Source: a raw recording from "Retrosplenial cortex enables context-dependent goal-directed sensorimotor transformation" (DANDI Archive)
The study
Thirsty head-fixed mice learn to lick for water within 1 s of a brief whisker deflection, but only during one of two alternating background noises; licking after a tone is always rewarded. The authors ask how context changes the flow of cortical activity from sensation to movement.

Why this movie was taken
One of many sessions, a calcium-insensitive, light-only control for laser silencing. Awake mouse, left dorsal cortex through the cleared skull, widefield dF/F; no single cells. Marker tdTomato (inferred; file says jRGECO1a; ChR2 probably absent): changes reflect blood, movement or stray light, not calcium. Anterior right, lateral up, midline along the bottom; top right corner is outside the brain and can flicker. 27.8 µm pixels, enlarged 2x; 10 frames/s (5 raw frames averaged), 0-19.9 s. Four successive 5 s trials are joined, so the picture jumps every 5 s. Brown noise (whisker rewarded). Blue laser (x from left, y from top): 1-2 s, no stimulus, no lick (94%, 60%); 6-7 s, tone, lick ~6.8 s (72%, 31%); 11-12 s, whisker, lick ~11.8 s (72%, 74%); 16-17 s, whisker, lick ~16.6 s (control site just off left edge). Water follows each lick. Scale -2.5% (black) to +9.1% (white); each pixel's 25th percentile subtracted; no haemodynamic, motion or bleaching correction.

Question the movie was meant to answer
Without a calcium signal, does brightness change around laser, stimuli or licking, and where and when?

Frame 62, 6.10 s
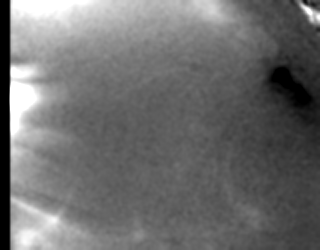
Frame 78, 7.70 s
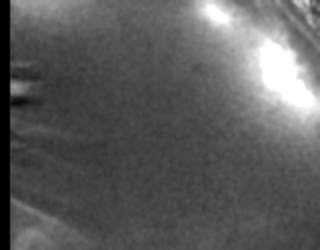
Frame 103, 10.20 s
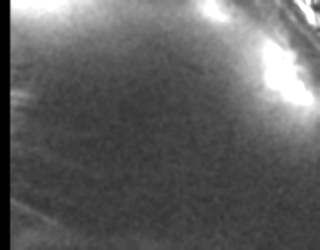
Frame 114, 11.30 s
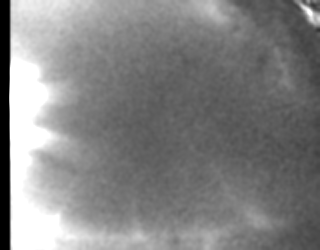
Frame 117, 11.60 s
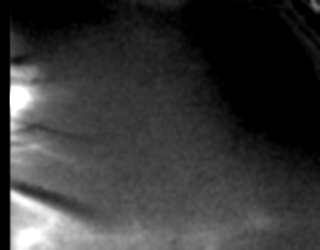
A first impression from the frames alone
Two-step fall: an early stimulus-timed transient, then a deeper fall about 0.2 s before the lick. Seen: after the tone the core falls below baseline at 6.1 s, partly rebounds at 6.2 s, and the fall is broad by 6.6 s (lick about 6.8 s). On the first whisker trial a patch falls at 11.4 s, shrinks at 11.5 s and is broad by 11.6 s (lick about 11.8 s). On the second, the glow collapses by 16.2 s, partly returns at 16.3 s and its core is far below baseline at 16.4 s (lick about 16.6 s). The early step leaves the posterolateral margin comparatively bright (6.1, 11.3, 16.4 s), whereas the later one engulfs it (6.8, 11.6 s). Inference: the first step may be a fast sensory-evoked face or body twitch and the second jaw opening or tongue protrusion. That would give two separate movement contaminants, inside the window where sensory-to-motor cortical flow is measured. Only three trials, with approximate lick times.

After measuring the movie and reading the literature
Face movement probably darkens cortex edge before licking
In mice whose brain label cannot report nerve activity, the front outer edge of the image darkened soon after the cue and the darkness spread in all seven trials with a lick, probably because the face or jaw was moving; two separate movements could not be shown.

Three tests this claim needs could not be run: alignment to jaw and whisker-pad video, 50 Hz alignment to cue and lick over many trials, and tone trials without licks. The available check for timing to the lick gave inconsistent answers. One or two movements therefore remains undecided.

A thirsty mouse hears a tone or feels a whisker move, opens its jaw and licks. The label here cannot report calcium, yet the image changes strongly in that interval. After the tone the anterolateral edge loses 9.5 points, regains 2.8 and falls again. The second whisker trial is similar but later; the first mostly slides. The rebound persists in never-clipped pixels. Thus the described two-step fall is real in 2 of 3 main-movie trials.

Across the opened control movies there are seven lick trials from three mice. In 7 of 7 the edge falls by at least 3.5 points within 0.4 s, and a lateral-dark, medial-bright pattern follows. That pattern is absent at comparable strength in 9 of 9 lick-free laser trials, though one, from mouse PB197, comes close (0.78 against 0.90 for the weakest lick trial). The rebound is clear in only 2 of 7, but display clipping prevents a fair core test in four.

Several results work against any neat two-event story. Rebounding edge dips occur elsewhere in the movie, and uniform brightening occurs without cue or lick. Two non-licked whisker trials in the same mouse give no clear answer, because a no-stimulus trial showed a similar dip. Other results work against a neat single-event story: the two spatial patterns in this movie have different time courses, and the apparent locking of the darkest moment to the first lick (r=0.93) drops to 0.22 with a slightly longer window and varies with direction. I withdraw that as support.

My preferred reading, at about 55%, is one growing face or jaw movement. The paper's mean jaw-opening onset of 103 ms in rewarded whisker trials makes the first step a plausible start of the lick itself. The jaw and the optical cause are inferred. A cue-evoked twitch remains possible at about 25%.

Frame averaging, clipping and lack of registration could distort the shape and hide rebounds but would not by themselves create a change restricted to the lick trials. The paper's main window is the first 120 ms, so most of the change falls later, although small dips within 0-80 ms in two other movies leave this open. PMC12119086 already names licking as a strong source of brain movement. What is left is a descriptive note about an artefact.

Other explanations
1) Two separate movements, cue-evoked twitch then jaw/tongue: about 25%. For: rebound in 2 of 3 main trials, two PCA patterns, early edge fall after the cue in 7/7 lick trials, known sound-evoked startle-like movement (PMC9905016). Against: rebound not seen in the other 5 lick trials (4 partly untestable); early fall and brightening also occur without cue or lick; jaw opening itself is expected at about 0.1 s.
2) Laser light or reaction to it: about 5% as main cause. For: the laser accompanies every stimulus in the laser movies; a 1.5% flash at 0.2 s in the main no-stimulus trial; 346 core drops 3.2 points in the 1.0 s frame. Against: broad pattern absent in 9/9 lick-free laser trials at lick-trial strength.
3) Haemodynamics: about 5% for the fast steps; may shape slow recovery.
4) Spontaneous dips falling after the cue by chance: about 10% as the source of the rebound detail, but poor for the 7/7 broad fall. Dips at 7.2, 7.9, 9.7 and 13.4 s rebound by 6-8 points, although these may be lick cycles, since later licks are not listed.

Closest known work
Nearest: PMC12119086 (opened, passages): GFP signals change with movement and stimuli, and chewing/licking movements involving the masseter are stated to be among the strongest drivers of brain movement. Same class of contaminant; it is mainly two-photon and attributes most GFP change to haemodynamics. Left as new: only the description of an edge-first, then broad, lateral-dark/medial-bright pattern in single widefield lick trials.
PMC8285666 (opened, passages): tdTomato control in a whisker-to-lick task; smaller task signals, positive midline and frontal signals; anticipatory jaw/tongue movement. No two-step fall in passages read.
PMC9905016 (opened, passages): sound-evoked stereotyped movements, some under 50 ms; concerns neural activity, not optics.
PMC13313688 (opened, passages): jaw onset and tdTomato averages.
PMC13326863 (search abstract only): whisking with subtle whole-body twitches.

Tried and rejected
Rebound as a repeatable marker: 2 of 7 lick trials. Trough locked to lick: r=0.93 in one analysis, but fails with a longer window or another direction, so dropped as a claim. Half-fall locked to stimulus: also direction-dependent (r -0.16 to 0.85; tjS1 rho 0.76), dropped. Core and posterolateral troughs do not track lick (rho -0.03, -0.09), though clipped; upper middle margin 0.17. Early/late map correlation (0.85 for tone) is edge-dominated and not used. Image shift not measurable without F0.
DATA PREPARATION: 5-frame averaging blurs timing to 0.1 s and cannot create a rebound, but may hide one; subtracting a constant 25th percentile per pixel changes the offset and apparent glow, not differences in time; clipping exaggerates the black area and hides rebounds (core up to 100% clipped). Joined trials jump only at 5, 10 and 15 s, at least 1 s before the events. dF/F division by a low F0 may amplify the margin. Selection of four trials per movie and no registration limit generality.

